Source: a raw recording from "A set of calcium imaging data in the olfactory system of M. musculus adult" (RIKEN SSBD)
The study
In vivo two-photon GCaMP imaging of the adult mouse olfactory system (sensory neuron cell bodies, their axon terminals in glomeruli, and mitral/tufted cells), comparing activity during nasal airflow and during odors at several dilutions.

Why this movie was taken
It is one trial of an odor series, not chosen for what it shows. The mouse is living and tracheotomized, with GCaMP3 in mitral/tufted cells (dendrites in glomeruli, inferred). Odor: benzaldehyde 1:100 (from the file name); artificial sniffing, one cycle per 0.6 s (inferred). Both panels show the same 509 x 509 µm field, 1.99 µm per pixel. Left: fluorescence in gray, lightly smoothed. Right: dF/F against the mean of 48-53 s, blurred; black no change, red +30%, yellow +80%, white +150% or more, blue -25%, cyan -50%. 88 frames, 0.429 s apart, 3-frame running mean, cover 39.9-77.3 s of an 81 s recording. Stimulus times are not recorded; onset near 55 s is inferred from signals in sampled trials of the series, and offset is unknown. No motion or bleaching correction; detector offset not subtracted. Sniffs cannot be resolved; fast flicker or banding may be aliasing.

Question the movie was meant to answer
Does fluorescence change in this field around the odor, and if so where, when, in which direction and for how long?

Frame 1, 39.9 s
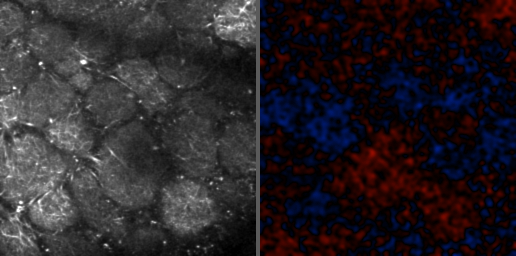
The mitral and tufted cells of the olfactory bulb are in a pre-odor state here, with only weak calcium fluctuations. Each rounded, finely textured territory, roughly 40-150 µm across, is a glomerulus. From other work, the axons of sensory neurons expressing one odorant receptor converge there and release glutamate onto the apical dendritic tufts of mitral/tufted cells, while periglomerular and short-axon cells inhibit terminals and tufts within and between glomeruli. GCaMP3 reports calcium entering those tufts during synaptic drive and spiking. Bright fibres running between glomeruli are probably dendrites of labelled cells, and the brighter glomeruli may hold more indicator or more resting calcium; one frame cannot separate these.

Because the trachea is bypassed, artificial sniffing sets nasal airflow, which alone can drive some sensory neurons mechanically (PMC13116878). Benzaldehyde will test which glomeruli are excited, which are suppressed, and for how long.

About 15 s before the inferred odor onset, calcium signal sits slightly above the later reference level in a central-to-lower group of glomeruli and slightly below it in several neighbours. These broad patches cross glomerular borders, so they may be shared airflow-linked or spontaneous activity, or aliased sniff rhythm, and are no evidence of odor coding.

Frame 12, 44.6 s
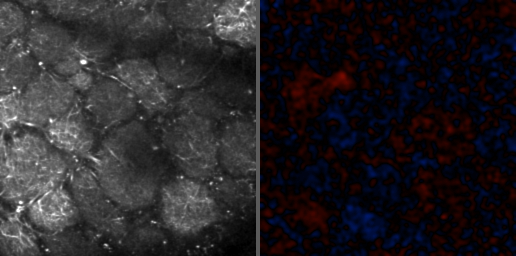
The mitral and tufted cells are still in their pre-odor state, and their glomerular calcium is fluctuating without settling at a new level. The central-to-lower rise and neighbouring dips seen at 39.9 s are gone within about a second. Weak rises and falls then come and go in other places, mostly well under 30%, while the resting fluorescence and layout of the tufts look unchanged.

Some of these fluctuations now follow single glomeruli, which refines the earlier note that they cross borders. One small glomerulus in the upper left stays slightly above reference from about 41.6 s and is clearest now, along with part of its larger neighbour. Tufts within a glomerulus share receptor input and are coupled by gap junctions and glutamate spillover (known from other work), so they probably rise and fall together, driven by airflow or spontaneous input. Slow sampling of sniff-locked activity could produce the same drift, so this sets the background that a benzaldehyde response must exceed.

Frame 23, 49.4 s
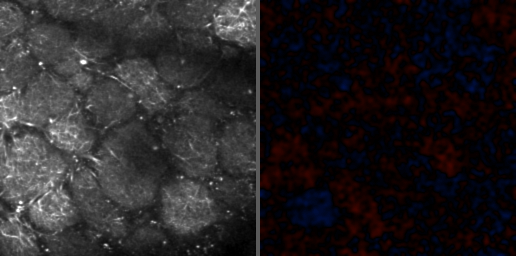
The mitral and tufted cells are still in their pre-odor state, and single glomeruli gain and lose a little calcium without any settling at a new level. The small upper-left glomerulus loses its slow rise by about 48.5 s, so that rise was transient. Its larger neighbour swings below, above and again below reference at intervals of about a second. A lower-left glomerulus, mostly slightly raised until 48.5 s, is now slightly below reference across its whole outline, while a right-central one brightens around 48.5 s and is already fading.

Whole glomeruli changing sign as units strengthens the idea that their tufts share input. Neighbours moving oppositely could reflect lateral inhibition or different sniff phases, but a 0.6 s sniff sampled every 0.429 s would alias to about 1.5 s, and several glomeruli do swing with about that period, so much of this flicker is probably the airflow rhythm seen through slow sampling. Glomerular changes stay within about 15%; since 48 s the frames also belong to the reference, which pulls them toward zero. Nothing here resembles a sustained odor response.

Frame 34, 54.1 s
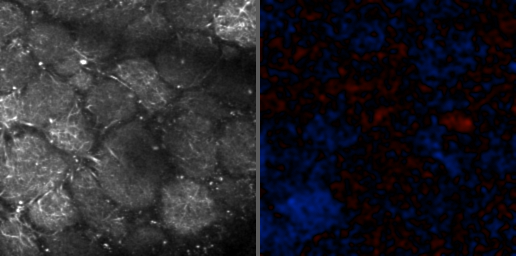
The mitral and tufted cells still show no clear odor response, but calcium has drifted down on the lower left. The lower-left glomerulus recovers from its 49.4 s dip and sits slightly above reference at 50.2 s. From about 51-52 s it and its large neighbour are mostly low, and by 53.7-54.1 s the smaller one reaches its deepest dip so far, about 8-10%, while the large neighbour is only a few percent down. Less excitatory drive or more periglomerular inhibition could lower tuft calcium this way. Because this begins before the inferred onset and is no larger than other pre-odor swings, it is probably background, though a slightly earlier onset cannot be excluded.

The upper part of the right-central glomerulus gains about 6-7% calcium from 53.2 s and holds it through 54.1 s, while tufts lower in that outline fall slightly. That could be a small separate glomerulus or a subset of dendrites. A plateau just three frames long is also what the averaging makes of a single brief event, so this may be one flicker rather than the start of a response; persistence must decide.

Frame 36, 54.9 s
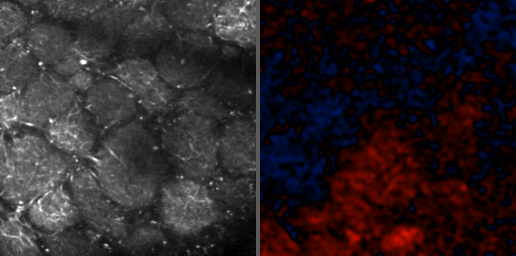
The mitral and tufted cells are probably beginning to respond to benzaldehyde, most convincingly in the small, dim glomerulus at the lower edge. Its calcium rises by about 20%, more than any glomerulus swung before odor, and the margin tufts beside it rise by about 10%. Each map averages three frames, so much of this may belong to a raw frame near 55.3 s, with the true rise nearer 60%. Receptor neurons newly driven by odor would release glutamate onto these tufts this fast. If the laser scans the field from top to bottom, odor arriving late in that frame would be caught only along the lower edge, so this need not mean that these cells lead.

Calcium also rises by about 10% across the large central glomerulus and the tufts below it, and by about 5% in the right-central and bright lower-right glomeruli. That part crosses borders and resembles the 39.9 s patch in place and size, so an airflow-linked swing is as likely as odor there.

The lower-left glomerulus loses its dip, while its large neighbour and other left-hand glomeruli stay slightly low, within background. The small right-central rise I flagged at 54.1 s had vanished by 54.5 s, so it was not the start of a response.

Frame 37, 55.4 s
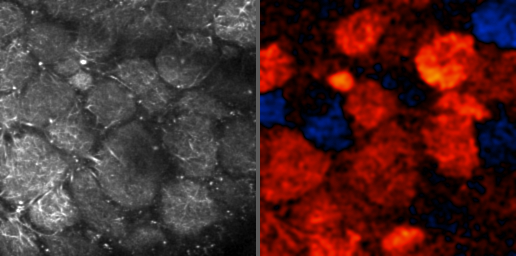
The mitral and tufted cells are now responding to benzaldehyde, almost certainly, because calcium jumps within one frame step in many whole glomeruli with sharp borders. The small upper-left glomerulus and the dim upper-right one rise most, to roughly 35-50%, and others along the top, left, right-centre and lower margin reach about 20-35%. The upper ones were at baseline at 54.9 s, so most of their rise probably belongs to the newest raw frame, near 55.8 s, where it would already be about 100%. Such broad recruitment suggests that this concentrated odor drives many receptor types.

Four glomeruli fall instead, by about 5-12%: the bright upper-right corner one, one at the right edge and two on the left, while the bright lower-right one barely changes. Periglomerular or short-axon inhibition could lower their tuft calcium, as could loss of airflow-driven input.

The large central glomerulus, up at 54.9 s, reaches only about 15% while others overtake it, so its early rise may have been partly an airflow swing and gives no secure order of recruitment. The large lower-left glomerulus now rises, so its earlier dip was not the start of suppression.

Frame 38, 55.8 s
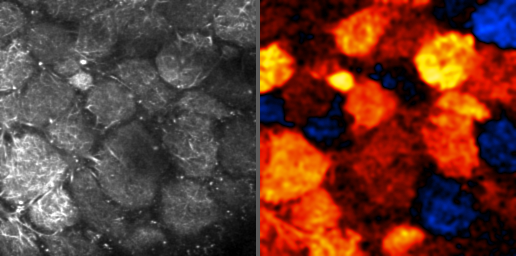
The benzaldehyde response is strengthening, and mitral/tufted tufts are diverging into excited and suppressed glomeruli. Calcium roughly doubles its rise in the dim upper-right, small upper-left and upper left-edge glomeruli, to about 65-100%. The large lower-left glomerulus and its neighbour reach about 50%, visible directly as brighter tufts. Fibres beside them at the lower-left margin rise too, so calcium is probably entering dendrites leading to the tufts as well, as expected if the cells are spiking. Because averaging still spreads the onset, this growth does not give a true rise time.

The bright lower-right glomerulus, flat at 55.4 s, now falls across its whole outline, and the upper-right corner dip deepens to about 20%. This later fall would fit lateral inhibition recruited by excited glomeruli. Loss of airflow drive is at least as plausible, because suppressed mitral/tufted calcium was nearly always matched by reduced glutamate input when both were imaged (PMC8059884). The two left-hand dips instead shrink slightly, so suppression there may be brief.

The large central glomerulus stays level near 15% while others climb, so odor drives it only weakly.

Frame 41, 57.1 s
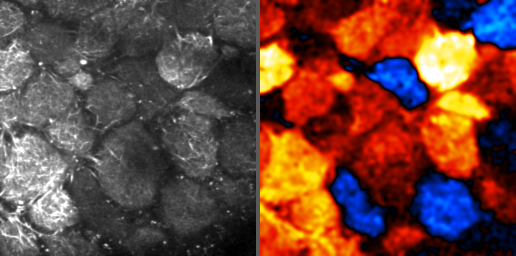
The benzaldehyde response is splitting by time course as well as sign. Mitral/tufted calcium in the dim upper-right glomerulus climbs to about 125% and holds, the left-edge one reaches about 100%, and the lower-left pair levels off around 65-70%. The small upper-left glomerulus instead peaks near 125% at 56.2 s and halves by 57.1 s, and its lower-right neighbour and the small lower-margin glomerulus also fade. Receptor adaptation or presynaptic inhibition of receptor terminals could cut drive this early.

Suppression is spreading late. A glomerulus bordering the upper-right responder, near baseline at 55.8 s, falls by about 25%, and an elongated one beside the lower-left pair, slightly raised until 55.8 s, falls by about 15-20%; both visibly dim. Because the upper-right corner glomerulus fell sooner, slow GCaMP3 decay alone poorly explains this delay, which suits recruited inhibition or receptor drive that is withdrawn after the first sniffs. The left-hand dips have gone, and the glomerulus just above the lower-left pair is now about 10% raised, so suppression can be brief.

The upper right-central tufts now outpace those below, supporting a separate glomerulus.

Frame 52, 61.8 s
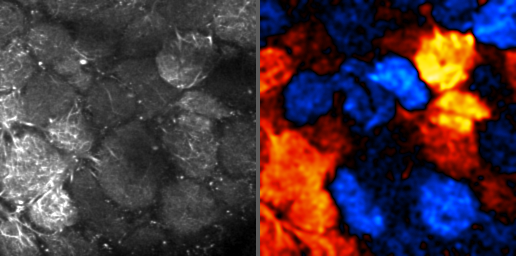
The benzaldehyde response is narrowing: a few glomeruli keep their mitral/tufted calcium while most weakly excited ones lose it and some turn suppressed. Between 57.1 and 58.8 s the rises at upper left, centre and lower margin collapse, and the small upper-left glomerulus goes from about 125% at its peak to below reference within three seconds. A round glomerulus left of centre falls below reference by 58.8 s, its left neighbour follows from 59.7 s, and a top one dips weakly by 61.0 s. Adaptation or presynaptic inhibition could remove drive, with lateral or post-excitatory inhibition pushing tufts lower; slight focus drift may add to these shallow dips.

The upper-right responder declines slowly to about 75-80%, the lower-left pair to about 40-50%, and the left-edge one faster to just under 30%. The upper right-central tufts ease to about 65%, while a band just below holds near 65% throughout. That outlasts GCaMP3 decay alone, so these cells are probably still driven, by continuing or lingering odor or recurrent excitation.

The four strongest suppressed glomeruli stay low throughout, and the right-edge dip persists weakly at about 5%.

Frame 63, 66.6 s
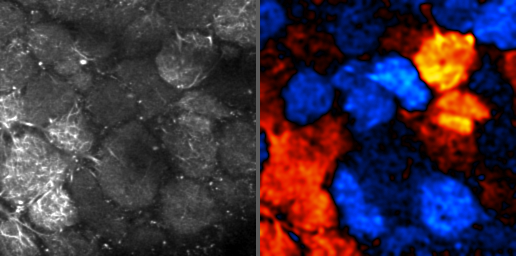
The mitral and tufted cells are settling into a slow late phase, in which excitation declines at different rates while suppression is maintained. Between 61.8 and 66.6 s, tuft calcium in the upper-right responder slips only to about 60-70% and the lower-left pair to about 30-35%, but the left-edge glomerulus loses most of its remaining rise by about 64 s. The upper right-central tufts now separate: the upper portion falls to about 45%, while a band just below stays near 60-70%, so two glomeruli or differently driven dendrites probably lie there.

Suppression completes its spread across the round glomerulus left of centre, which was patchy at 61.8 s and low throughout by 63.5 s, then steady. The strongest suppressed glomeruli show no recovery or rebound.

No shared step marks odor offset. Lingering benzaldehyde, recurrent excitation and persistent inhibition could all contribute, though slow focus drift or bleaching could deepen the weak dips.

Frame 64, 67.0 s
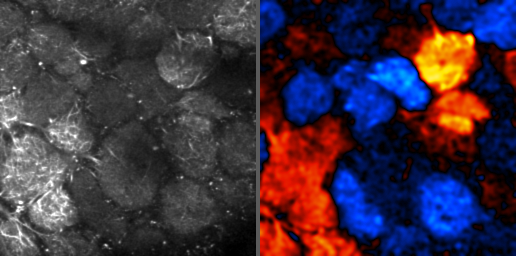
The mitral and tufted cells stay in the slow late phase, with no glomerulus switching sign and no shared drop that would mark the end of the odor. The only hint of change is in the right-central tufts. Calcium in the upper portion, in the stronger band just below it and in the weakly raised tufts beneath slips by a few percent, while the upper-right responder and the lower-left pair hold. This would fit excitatory drive fading separately in each glomerulus, but these two maps share most of their raw frames and the step is no larger than ordinary flicker, so later frames must confirm it.

The suppressed glomeruli keep their depth and sharp outlines, including the bright lower-right one next to these fading tufts. Suppression is therefore not visibly tracking this small loss of neighbouring excitation, though 0.4 s is too short to test whether the two are linked.

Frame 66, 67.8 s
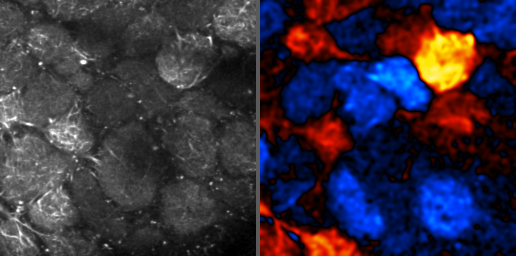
The mitral and tufted cells of the lower-left pair abruptly lose the excitation they had held for seconds. Their tuft calcium falls from about 30-35% to near reference within 0.9 s, and both glomeruli visibly dim. The right-central tufts lose more than half their rise at the same time, confirming the decline hinted at 67.0 s. Odor offset, about 12 s after onset, is now the likely cause, by removing receptor drive, because two repeat trials show the same selective step within about half a second of this moment.

The loss is selective: the upper-right responder strengthens to about 80%, and the glomerulus just above the pair stays raised. Lingering odor or recurrent excitation may sustain these cells. A glomerulus just above the small upper-left one climbs to about 20%, and top-edge tufts also rise, perhaps through disinhibition or returning airflow drive; the small upper-left glomerulus itself stays suppressed.

Suppression eases in the same second in the upper-right corner glomerulus, the right-edge one and the left neighbour of the round one, which would fit return of their airflow drive. It persists in the bordering, round, elongated and bright lower-right ones. The lower-left fibres lose about half their rise along with the pair, as expected if some of them serve it, while nearby marginal tufts stay raised.

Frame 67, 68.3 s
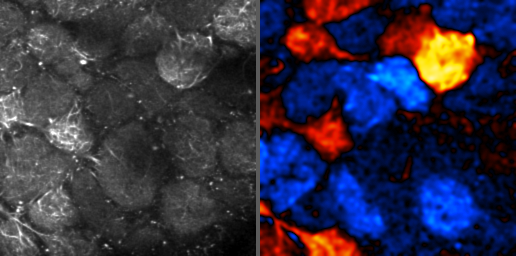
The large lower-left glomerulus has gone from losing its excitation to being suppressed. Its mitral/tufted calcium now averages about 15% below reference across nearly its whole outline, and its tufts look dimmer, while its smaller neighbour slips only about 5% below. Loss of odor drive alone should return tufts to baseline, so this undershoot suggests inhibition outlasting excitation, after-hyperpolarization or lost airflow drive. Before odor this glomerulus never dipped by more than a few percent, so a background swing is an unlikely cause, though frame averaging smears the true step.

The right-central tufts lose all their remaining rise, at almost the same moment as the pair, and the upper portion slips about 10% below reference, so it too crosses from excitation to suppression. This shared timing strengthens odor offset as the cause without proving it, because the upper-right responder holds near 80%. The glomerulus above the small upper-left one, the top-edge tufts and the glomerulus just above the pair strengthen to about 20-25%; these off-type rises would fit disinhibition or returning airflow drive. The upper-right corner glomerulus continues to recover, but the bordering, round, elongated and lower-right ones show no change, so their inhibition or reduced drive persists.

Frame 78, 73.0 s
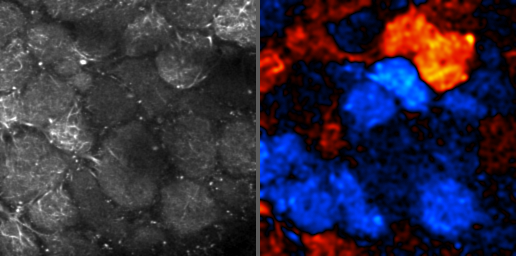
The mitral and tufted cells are partly returning toward baseline, each glomerulus at its own pace, while several gain calcium late. The upper-right responder declines steadily from about 80% to 50%, and the lower-left margin tufts also fade. The glomerulus just above the lower-left pair roughly halves, mostly by 70 s; the one above the small upper-left glomerulus and the top-edge tufts fade more slowly, so their rise around odor offset was temporary.

Suppression eases selectively: the bright upper-right corner glomerulus is back at baseline by about 69 s, and the left neighbour of the round one by about 72 s. The glomerulus bordering the responder, the round one, the elongated one and the lower-right one stay low. The upper right-central tufts settle about 15-20% below reference, and the pair's smaller member deepens to about the same level. Inhibition or missing airflow drive therefore seems to arise or persist locally where odor had excited cells as well as where it had not.

The responder's upper-left neighbour climbs gradually from about 20% to 40%, and upper left-edge tufts reach about 20%. A glomerulus above the responder and the small lower-margin one cross from slightly suppressed to about 15% raised. Disinhibition, returning airflow input or a slow off response could explain this; off responses are known in neurons around glomeruli (PMC3578271).

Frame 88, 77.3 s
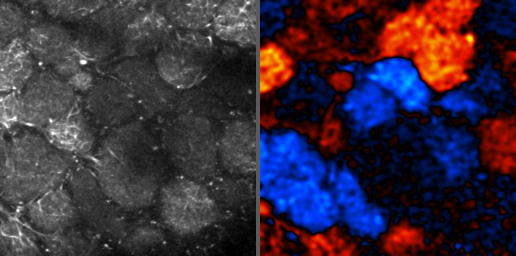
The mitral and tufted cells are still not back to baseline about 22 s after the inferred odor onset; suppression lifts in some glomeruli and persists in others. The bright lower-right glomerulus, suppressed since 55.8 s, recovers smoothly from about 20% below reference to baseline, and its tufts visibly brighten. The bordering, round and elongated glomeruli stay low, and the lower-left pair sinks to 20-25% below. Inhibition, or loss of airflow drive, therefore probably ends locally rather than across the bulb.

Late calcium gains spread: the upper left-edge glomerulus reaches about 45%, one above the upper-right responder about 35%, and the small lower-margin glomerulus about 35% before slipping. The small upper-left glomerulus, excited and then suppressed by odor, turns positive again at about 20%. The responder fades little. Disinhibition, returning airflow drive or rebound firing could raise these tufts. Their staggered timing argues against one shared input. Repeat trials show most of the same late gains with each baseline restored beforehand, which argues against steady focus drift.

At 77.3 s a right-edge glomerulus rises to about 15% as lower right-central tufts dip by about 10%. This may be lateral inhibition, but it resembles the opposite swings before odor.

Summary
Each glomerulus pools receptor neuron input onto mitral/tufted tufts, where GCaMP3 reports calcium; local inhibitory neurons can restrain terminals and tufts (known from other work). From 39.9 to about 54 s, tuft calcium fluctuated by at most about 15%, partly with the 1.5 s period expected from aliased sniffing. A rise along the lower edge at 54.9 s was probably the first odor signal, and by 55.4 s whole glomeruli responded, most rising and a few falling. By 57.1 s the upper-right responder had gained about 125% and the lower-left pair about 65-70%, while four glomeruli were suppressed by about 15-35%. Weak excitation collapsed by 58.8 s, some of those glomeruli turning suppressed; stronger responders declined at separate rates. At 67.4-68.3 s the lower-left pair and right-central tufts lost excitation, probably at odor offset; the large lower-left glomerulus and upper right-central tufts fell below reference, while the upper-right corner glomerulus recovered and several upper glomeruli rose. By 77.3 s the lower-right glomerulus had recovered, the responder was still raised by about 45% and others had gained calcium. Probably receptor drive, adaptation and inhibition balance differently in each glomerulus.

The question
Yes, with limits on exact timing. Fluorescence changes in both directions, by whole glomeruli, far beyond the pre-odor swings. Onset lies between 54.9 and 55.4 s in the averaged maps; 57.1 s shows excitation and suppression side by side. Durations range from one or two seconds to over 20 s: the upper-right responder and its suppressed neighbour both persist at 77.3 s. The abrupt losses near 67.8 s probably mark offset, about 12 s after onset, because two repeat trials show onset and the same selective losses within one or two frames of these times. The movie cannot fix latency or final duration, because stimulus times are missing, frames are averaged and it ends before full recovery. Repeats with one odor show reproducibility, not odor specificity.

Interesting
1. Excitation returns. The left-edge glomerulus, at about 100% at 57.1 s, lost its rise by about 64-68 s yet is at about 45% at 77.3 s; the small upper-left and lower-margin ones go from excited to suppressed to raised. The left-edge and lower-margin returns recur in both repeat trials, so they are unlikely to be drift, but the cause, perhaps disinhibition or returning airflow drive, is uncertain. Vary odor duration, stop the airflow, and image receptor terminals too.

2. Excitation becomes suppression. The large lower-left glomerulus and the upper right-central tufts cross reference within about a second near 68 s and stay about 15-20% low. All three trials agree, so the event is secure. Inhibition outlasting drive is plausible, as is reduced receptor input: suppressed mitral/tufted calcium is nearly always accompanied by reduced glutamate (PMC8059884). Image glutamate and calcium together and block GABA receptors locally.

3. Resting brightness hardly predicts sign. The bright upper-right corner and lower-right glomeruli were suppressed and the dim upper-right one rose greatly, but the bright lower-left pair was excited, and across the field the relation is weak. Odor may silence airflow-driven cells, which recovery of the corner glomerulus at the likely offset would fit; confidence is low. Compare airflow on and off, correct the detector offset, and image many fields.

